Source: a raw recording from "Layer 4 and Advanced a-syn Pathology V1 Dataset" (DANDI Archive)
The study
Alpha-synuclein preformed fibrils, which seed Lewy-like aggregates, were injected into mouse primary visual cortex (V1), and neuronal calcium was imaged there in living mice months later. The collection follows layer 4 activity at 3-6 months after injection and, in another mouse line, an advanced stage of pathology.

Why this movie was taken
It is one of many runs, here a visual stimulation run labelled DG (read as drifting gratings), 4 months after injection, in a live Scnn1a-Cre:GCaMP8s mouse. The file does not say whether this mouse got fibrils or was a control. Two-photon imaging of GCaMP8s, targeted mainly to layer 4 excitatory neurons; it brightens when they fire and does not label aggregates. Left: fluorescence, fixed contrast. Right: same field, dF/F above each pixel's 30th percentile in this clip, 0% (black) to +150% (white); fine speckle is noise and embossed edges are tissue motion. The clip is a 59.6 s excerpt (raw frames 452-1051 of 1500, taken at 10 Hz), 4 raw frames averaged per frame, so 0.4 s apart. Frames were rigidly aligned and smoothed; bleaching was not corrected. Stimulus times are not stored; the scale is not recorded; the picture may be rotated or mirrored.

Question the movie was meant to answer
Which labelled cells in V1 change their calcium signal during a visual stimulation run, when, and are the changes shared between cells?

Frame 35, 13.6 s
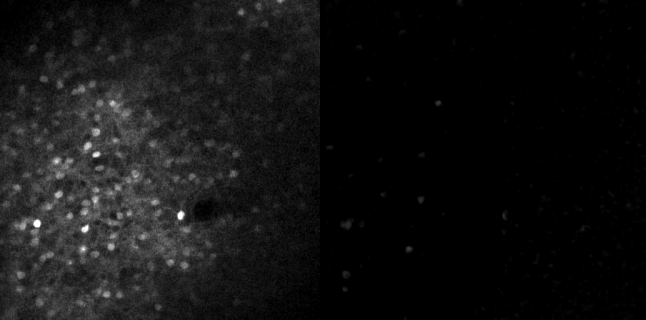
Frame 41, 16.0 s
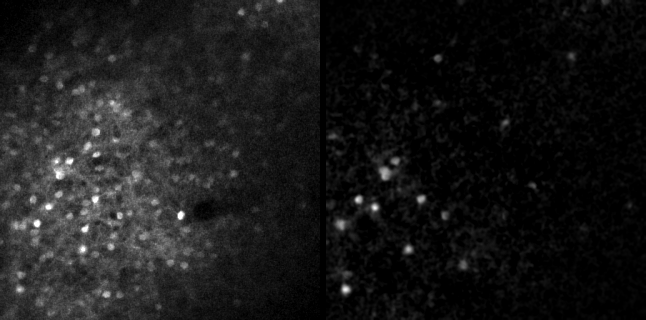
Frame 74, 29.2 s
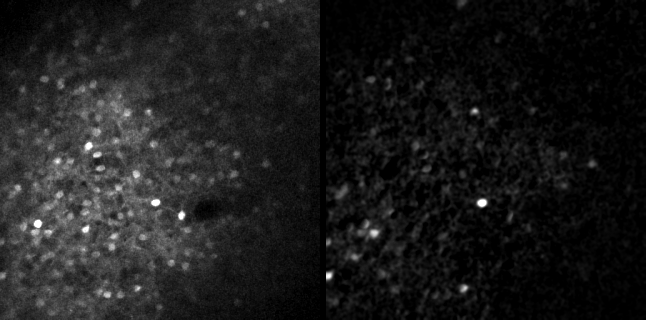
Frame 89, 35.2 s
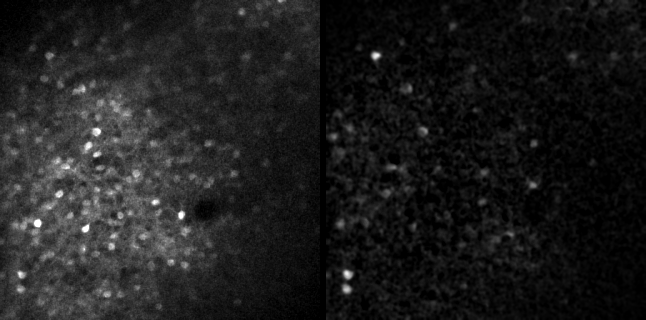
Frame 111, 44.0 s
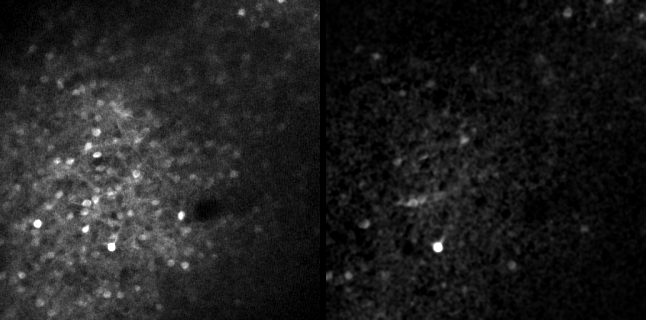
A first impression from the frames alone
The 14.4-16.8 s group seems to return later as two different subsets. Seen: somata active at 15.2-16.8 s reappear at matching positions in the later close-ups. One subset, the lower-left pair and two left-side somata, is bright again around 34-41 s. Another, the upper cluster soma, the right cell of the adjoining pair and a lower mid-field soma, is bright again at 47.6-49.2 s. The lower soma of the tight cluster and the isolated lower cell are not clearly back in either. The notes treat the 34 s and 47 s groups as new. Known: V1 neurons share partly overlapping tuning, and spontaneous activity can reuse evoked ensembles. Inference: a group that fired together may be a temporary merger of two sub-assemblies, for example cells sharing one stimulus feature, or an arousal event that recruits both.

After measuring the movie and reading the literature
One neuron group later fires in separate subsets
In a mouse's visual cortex 13 measured nerve cells lit up together for a few seconds; four of them later returned only in one bout and four only in another, but the whole group does not divide more cleanly than chance and the division was absent in a second recording of the same cells.

The tests that the sub-assembly idea needs came out against it, or could not be run. Stimulus times are missing, so tuning is untested.

Between 14.4 and 16.8 s, 13 of 208 measured ROIs are active together. The first reader saw part of the group return at 34-41 s and another part at 47-49 s, and proposed that two sub-assemblies had briefly merged.

The core sighting is real for five cells. Three left-side cells that rose 135-217% at 15 s rise 84-212% at 34-41 s and are silent at 47 s; the upper cluster cell and the right cell of the pair do the reverse. Motion and neuropil weight do not explain it. Two named members fail: the lower mid-field cell of 47 s was silent early and lies 28 px from the early one, and the upper cell of the lower-left pair was weak early. Three further members had already been bright during 0-12.4 s, so the 15 s event is better seen as one of several overlapping bouts.

Of the 13, four return only in the first window, four only in the second, one in both and four in neither. Each overlap exceeds shifted traces, but the windows were chosen after viewing, and scanning all window pairs shows no excess. Exclusivity is at chance (1 against 1.9, p=0.34), though with 13 cells that test is weak. The better test takes all 13 and seeks their best two-way division outside the bout: it is no cleaner than chance (p=0.475). Seven hand-picked cells do divide cleanly (p=0.003), which counts for the idea but reflects their selection.

Another run of the same mouse at the same age overlaps this field (21 sd); 13 of 14 cells tried fell inside it and were matched locally. The two sets vanish there: 0.11 and -0.08 within, 0.15 between, rank 14 of 21. The run can reveal stable pairing: over 75 matched cells, correlations carry over (r=0.36), also among weakly active pairs. Individual strong pairs are often lost, so this is evidence against stable sets, not proof.

I commit to ordinary overlapping participation (about 82%). Its cause, shared tuning or state, is inferred. Averaging cannot create the pattern, but a one-minute excerpt makes a few long bouts look like separate blocks.

No source paper was found. Overlapping and transient V1 ensembles are published, nearest in PMC8376248 and also PMC11015011; nothing of principle is left as new.

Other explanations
1. Two real sub-assemblies that merged for one bout. For: clean blocks in the hand-picked cells. Against: no split in all 13, exclusivity at chance, absent in 1 of 1 second runs. About 7%.

2. One arousal or locomotion event recruiting unrelated cells. For: several onsets at 14.4-14.8 s with a global brightness rise. Against: only 13 of 208 ROIs pass threshold; local neuropil rises just 4-22%. No running or pupil record, so untestable. About 9%.

3. Artefact of motion, focus, neuropil or processing. Against: residual motion 0.5 px or less; result independent of neuropil weight 0-1 and of high-pass. It does account for one named soma (misidentified neighbour) and the flat plateaus (display clipping). About 2% for the rest.

4. Fibril pathology: untestable, injection not recorded; nothing needs it.

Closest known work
Nearest: PMC8376248 (opened, passages), Long-term stability of cortical ensembles. Same: two-photon ensembles in mouse V1, evoked and spontaneous; under 20% of neurons belong to more than one stable ensemble, about 50% to only one; some ensembles are transient. Differs: layer 2/3, formal clustering, weeks, no fibrils. Left as new here: only that an overlap of this kind is seen in a layer 4-targeted GCaMP8s clip, which is not a new principle.

PMC11015011 (opened, passages): V1 neurons can participate in multiple onsembles and offsembles. Same: overlapping membership. Differs: volumetric, with running records; in the passages read, no test of a bout later splitting.

PMC7092962 (opened, passages): about 90% of layer 4 neurons respond to gratings, with broader tuning than superficial cells, so overlap is expected. Differs: tuning by depth, not ensembles.

PMC8643497 (opened, passages): fibril-seeded cortical dysfunction; striatal injection; no sub-assemblies in the passages seen.

PMC6971207 (abstract only): layer 4 V1 imaging of response plasticity.

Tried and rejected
Tests the claim needs:
- Exclusivity within the group: run, at chance, low power.
- Unselected split of all 13 cells: run, at chance.
- Recurrence in another run: run, absent in 1 of 1.
- Alignment to gratings: could not be run. A 4.0 s rhythm in mean brightness is the top or near-top period in all six movies, probably the stimulus cycle, but main-movie onsets do not lock to 4.0 s and no repeating direction order appears. Onsets did peak at 2.7 and 7.1 s, just above a null that ignores burstiness.
- All 1500 raw frames: not available.

Also: subgroup-spread test over all bouts gave p<0.05 in 5/14, 5/19, 3/10, 2/6 and 1/3 bouts (main, other6, other4, other3, other5; other2 had none testable), uncorrected and overlapping in time, so a hint only. One 6-month movie (other4) showed a largest pairwise overlap above chance (8 against 4.6, p=0.03), not corrected for six movies. The 6-month movie of this mouse registered at only 4.5 sd and was not used.

Could processing make it? Averaging 4 frames blurs onsets below 0.4 s and could hide order, but cannot create bouts of seconds at different cells. The dF/F baseline changes scaling only, and traces came from the left panel. Excerpting matters: 60 of 150 s leaves few bouts, so long bouts look like clean blocks. A single plane cannot exclude out-of-plane light.

